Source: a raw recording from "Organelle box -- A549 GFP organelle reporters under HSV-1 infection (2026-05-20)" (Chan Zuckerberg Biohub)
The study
Live A549 human lung adenocarcinoma cells, each well carrying one GFP-tagged organelle marker, are left uninfected or given mCherry-tagged herpes simplex virus 1 (HSV-1) at MOI 3, and imaged by spinning-disk confocal every 3 hours.

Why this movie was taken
It is one of 14 fields from infected well C4 with this marker; 9 fields of well D4 are the uninfected control. Fields of one well may overlap and are not independent replicates. Nobody chose it for what it shows. Four panels of one field: top left, GFP-tagged EEA1 (early endosomes), a maximum projection that may not span the cells' whole depth; top right, label-free phase; bottom left, the virus's mCherry, which fills infected cells; bottom right, Hoechst (DNA). The last three are single planes. Only 3 frames, at 0, 3 and 6 h after virus was added; later frames had no cells in focus and were cut. Cells can move, divide or detach unseen between frames. 0.349 µm per pixel. Fluorescence has fixed contrast, gamma 0.7, and can saturate; bleaching, drift and focus are uncorrected.

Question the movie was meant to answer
Do the EEA1 signal, cell shape, nuclei or viral mCherry change over the first 6 h after virus is added, and in which cells?

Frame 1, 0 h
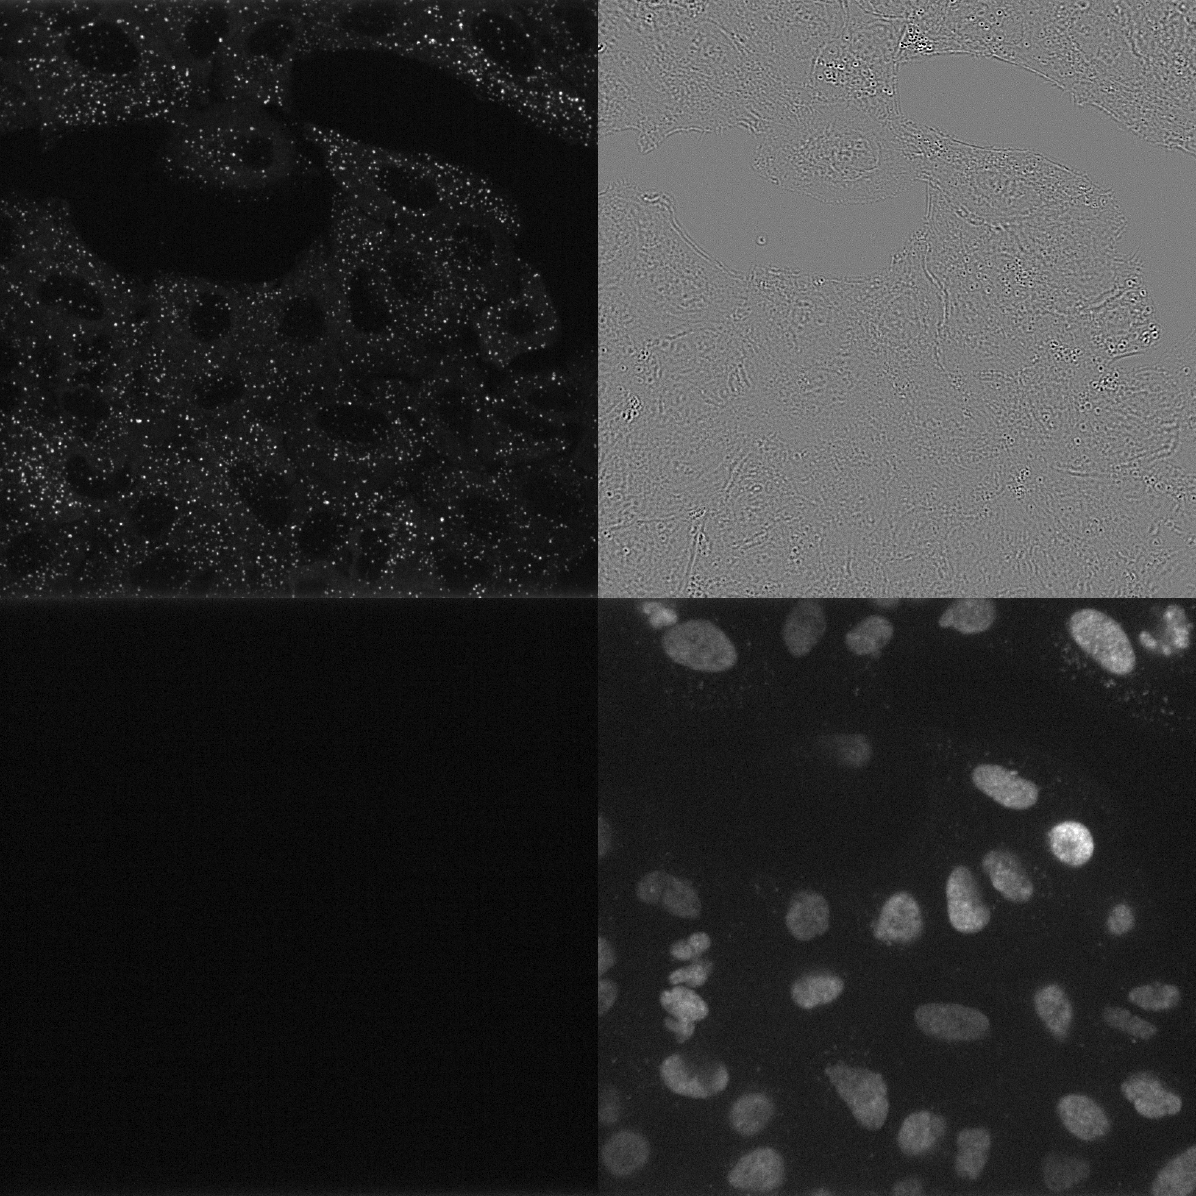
These A549 lung epithelial cells form a flat, nearly continuous sheet with free edges around bare gaps, and at 0 h they show no sign of viral gene expression: the mCherry panel is empty. Their early endosomes appear as many small, separate EEA1 puncta scattered through the cytoplasm and largely absent over the nuclei. EEA1 is known to bind Rab5 and the lipid PI3P on early endosomes and tether them for fusion, so incoming cargo can be sorted for recycling or degradation. The faint haze between puncta is probably unbound cytosolic EEA1. Puncta density varies between cells, a baseline difference that later comparisons must allow for.

HSV-1 is known to enter by fusing at the plasma membrane or after endocytosis, depending on the cell type; capsids then deliver DNA to the nucleus. The experiment asks whether the endosomes change as viral genes switch on, with mCherry reporting expression rather than entry.

Most nuclei are smooth interphase ovals, but several are lobed or fragmented, and one, near the sheet's free edge, is round and unusually bright, perhaps condensing for mitosis or simply compact. These abnormalities are present at the start, so they cannot be credited to viral replication. The cell extending into the gap has a dim, blurred nucleus, probably out of the focal plane.

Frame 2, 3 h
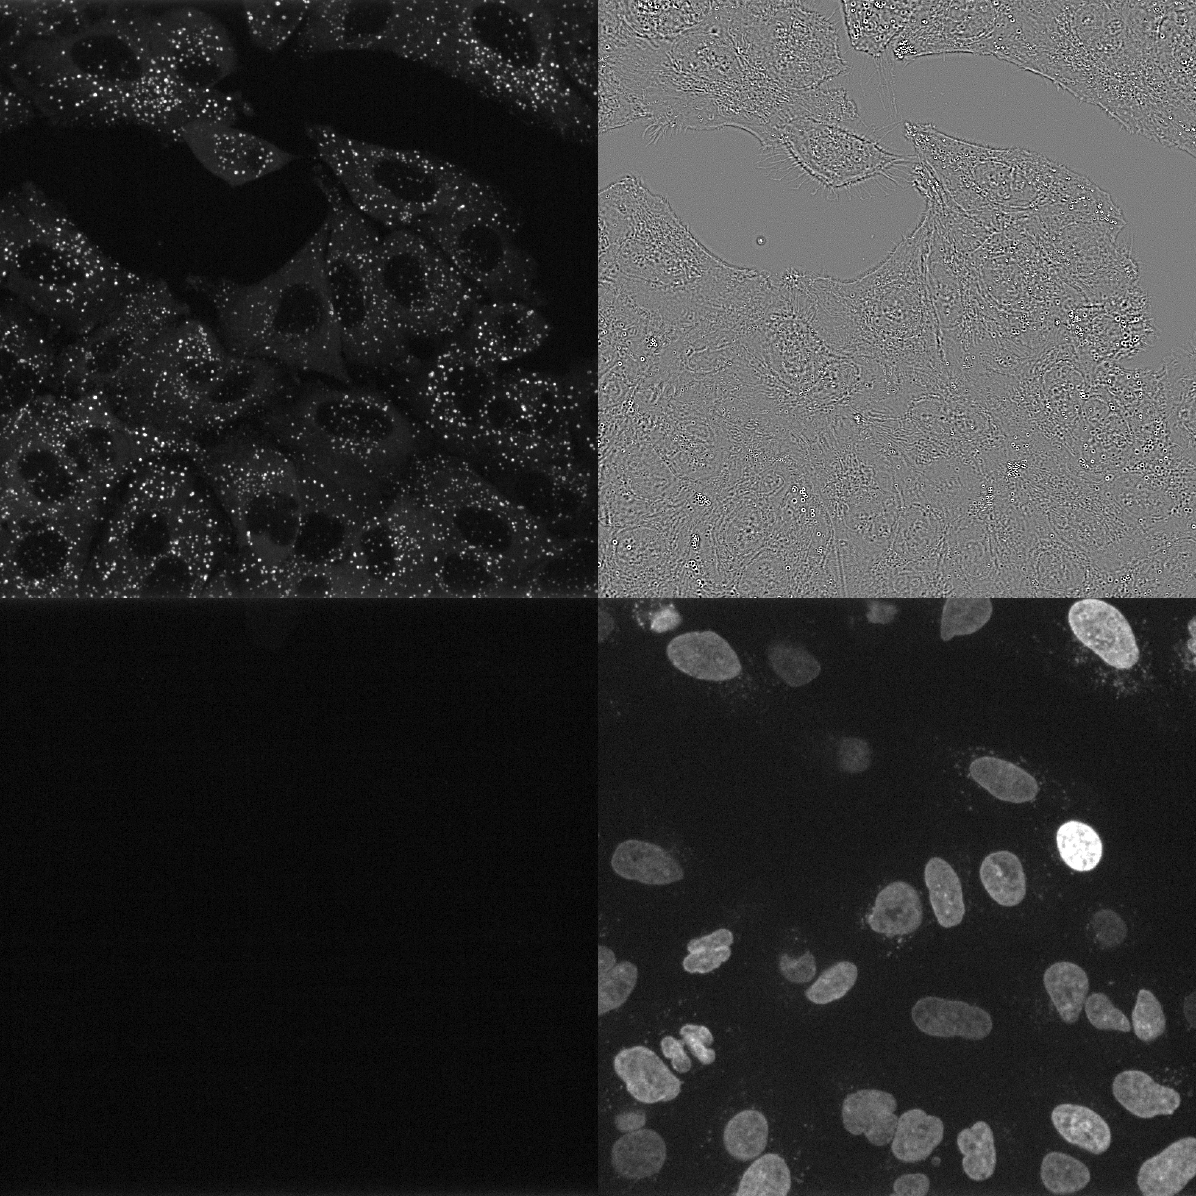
The cells facing the gaps have pulled in their margins. The cell that was spread across the gap is now a compact spindle, fringed with fine threads, probably retraction fibres left at old adhesions. Contact between its upper neighbours has also opened, with threads spanning the break, and EEA1-poor seams have appeared between cells deeper in the sheet. Contractility or weakened adhesion could explain this, and ordinary migration or handling stress could too.

EEA1 puncta look larger, brighter and more clustered beside many nuclei, but most of this is probably sharper focus: they have only reached the brightness and perinuclear bias that uninfected cells show from 0 h onward, and nuclei and phase detail sharpened with them. In two retracting cells the rearrangement is plainer. The spindle's endosomes form a ring of large puncta around its nucleus, and in the large cell with the big oval nucleus, across the other gap, they have drawn back from the free margin toward the nucleus. Endosomes moving inward as a cell retracts would produce this.

mCherry remains undetectable in nearly all cells. One cell at the upper edge of the gap has a barely visible patch, possibly the first viral expression, so retraction is under way before most cells have detectable reporter.

The bright nucleus is still intact and rounded after 3 h, which makes mitotic condensation at 0 h unlikely. Lobed nuclei persist.

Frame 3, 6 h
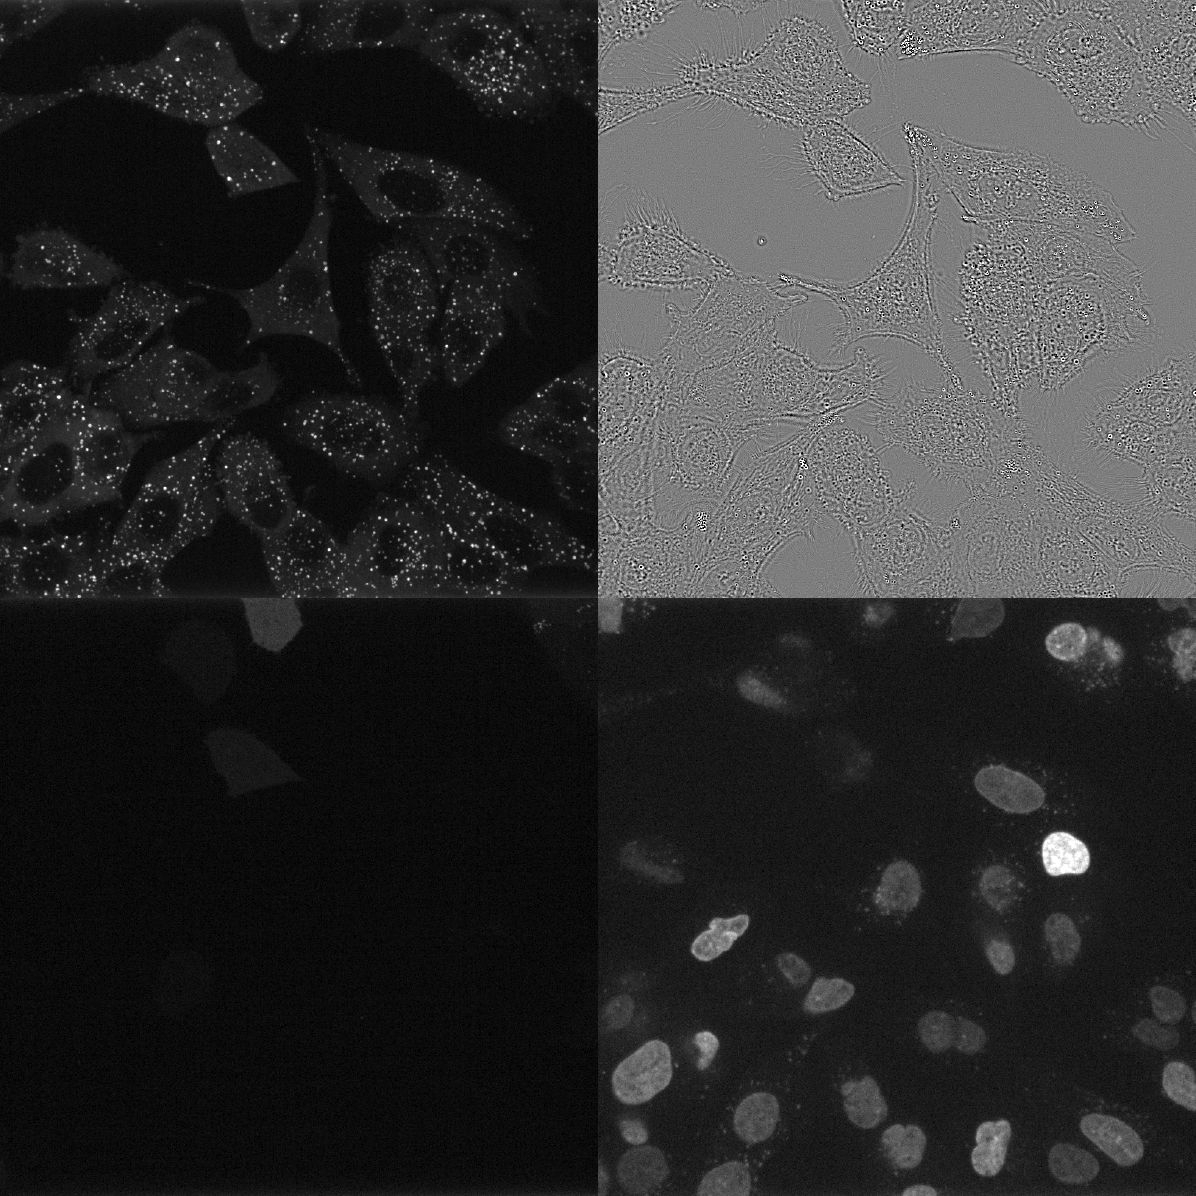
Viral gene expression is now detectable in a minority of cells. The cell with the faint patch at 3 h is now much the brightest for mCherry, confirming it as an early expresser. The spindle cell and its larger upper neighbour are dimmer, a cell cut by the upper right corner is about as dim as that neighbour and also holds bright mCherry specks, and one cell in the lower sheet is barely above background. Since MOI 3 should infect most cells, many others are probably infected but still below detection.

The sheet is breaking up into narrower, separate cells trailing retraction fibres. Cells cover about 58% of the field, down from about 75% at 3 h, whereas uninfected sheets held or gained ground over the same 6 h. Reporter-negative cells retract too, including the now star-shaped central cell, so visible mCherry does not predict shape change. Undetected infection could explain this, as could a stress particular to this well.

EEA1 puncta persist. The spindle has lost its perinuclear ring and keeps fewer distinct puncta over haze, but the reporter-negative central cell is also sparse, as it was at 3 h. Punctum density overlaps between mCherry-positive and negative cells, so no infection-specific endosome change is evident.

Two smooth nuclei in reporter-negative cells appear to have folded: a long oval one in the lower sheet is now deeply notched into two lobes, and in place of the big oval one near the upper edge lie a rounded body and smaller lobes. Retraction may be buckling them. Other nuclei look smaller or dimmer, partly because thickening cells carry them out of the single plane. The bright nucleus remains intact.

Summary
EEA1 tethers early endosomes so that incoming cargo can be sorted, while HSV-1 delivers its DNA to the nucleus and its mCherry reports later expression. At 0 h the A549 cells formed a nearly continuous, flat sheet with small, scattered EEA1 puncta and no detectable mCherry. By 3 h the cells at the gaps had pulled in, one becoming a compact spindle with probable retraction fibres and its endosomes ringed around the nucleus. EEA1 puncta looked larger, brighter and more perinuclear, but only up to the level uninfected cells show throughout, so sharper focus probably explains most of it. One cell showed a barely visible mCherry patch. By 6 h that cell was the brightest for mCherry; three others were dim, one was barely detectable, and most remained negative. The sheet had separated into narrower cells, many reporter-negative, and cell cover fell from about 75% to 58%. EEA1 puncta persisted throughout. Shape change therefore came before widespread reporter expression. Three uninfected fields did not break up, which favours an effect of infection over general culture stress. In Vero cells, the early viral protein ICP0 moves to the cytoplasm and dismantles microtubules, with cytoplasmic ICP0 abundant after about 5 h (PMC2882321); it might contribute to the later break-up, but nothing here reports it.

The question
MCherry rises: absent at 0 h, barely visible in one cell at 3 h and present in about five at 6 h. Cell shape changes clearly, starting at the gap edges by 3 h and spreading through the sheet by 6 h, in reporter-positive and reporter-negative cells alike. Two other fields of the infected well, one overlapping this one, also lost cover by 6 h, while three uninfected fields held or gained it; with one well of each kind, a well-specific stress is not excluded. EEA1 shows no clear infection effect: the 3 h brightening is mostly a recovery to uninfected levels as focus improves, and punctum density at 6 h overlaps between mCherry-positive and negative cells. Individual retracting cells do gather endosomes near the nucleus. Two smooth nuclei in reporter-negative cells appear to have folded or become lobed by 6 h. Otherwise nuclear changes are inconclusive: lobed nuclei were present at 0 h and occur in uninfected cells, where Hoechst also dims over time, and it is a single plane.

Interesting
1. The spindle had a ring of large EEA1 puncta at 3 h, when mCherry-negative, and fewer distinct puncta over haze at 6 h, when mCherry-positive. The mCherry-negative star-shaped cell was sparse at both times. They may hold less PI3P or active Rab5 on endosomes, or differ in EEA1-GFP expression or thickness. The loss in one cell is fairly clear; the cause is uncertain. A PI3P probe, total EEA1 staining and a viral immediate-early protein stain would separate these.

2. Bright mCherry specks at 6 h lie within the dimly filled upper right cell, not apart from an expressing cell. An overlapping field shows many more in its neighbour, and uninfected fields have almost none, so ordinary lysosomal autofluorescence is unlikely. They could be mCherry concentrated in lysosomes, or internalised virus or debris. Their presence is certain, their identity unknown. Capsid and LAMP1 staining would test this.

3. Hoechst-positive dots surround several nuclei, some already at 0 h, and occur in uninfected fields too, so they are not a sign of infection. They could be mitochondrial DNA, dye in lysosomes, DNA fragments or mycoplasma. Mitochondrial and lysosomal markers and mycoplasma PCR would distinguish them.

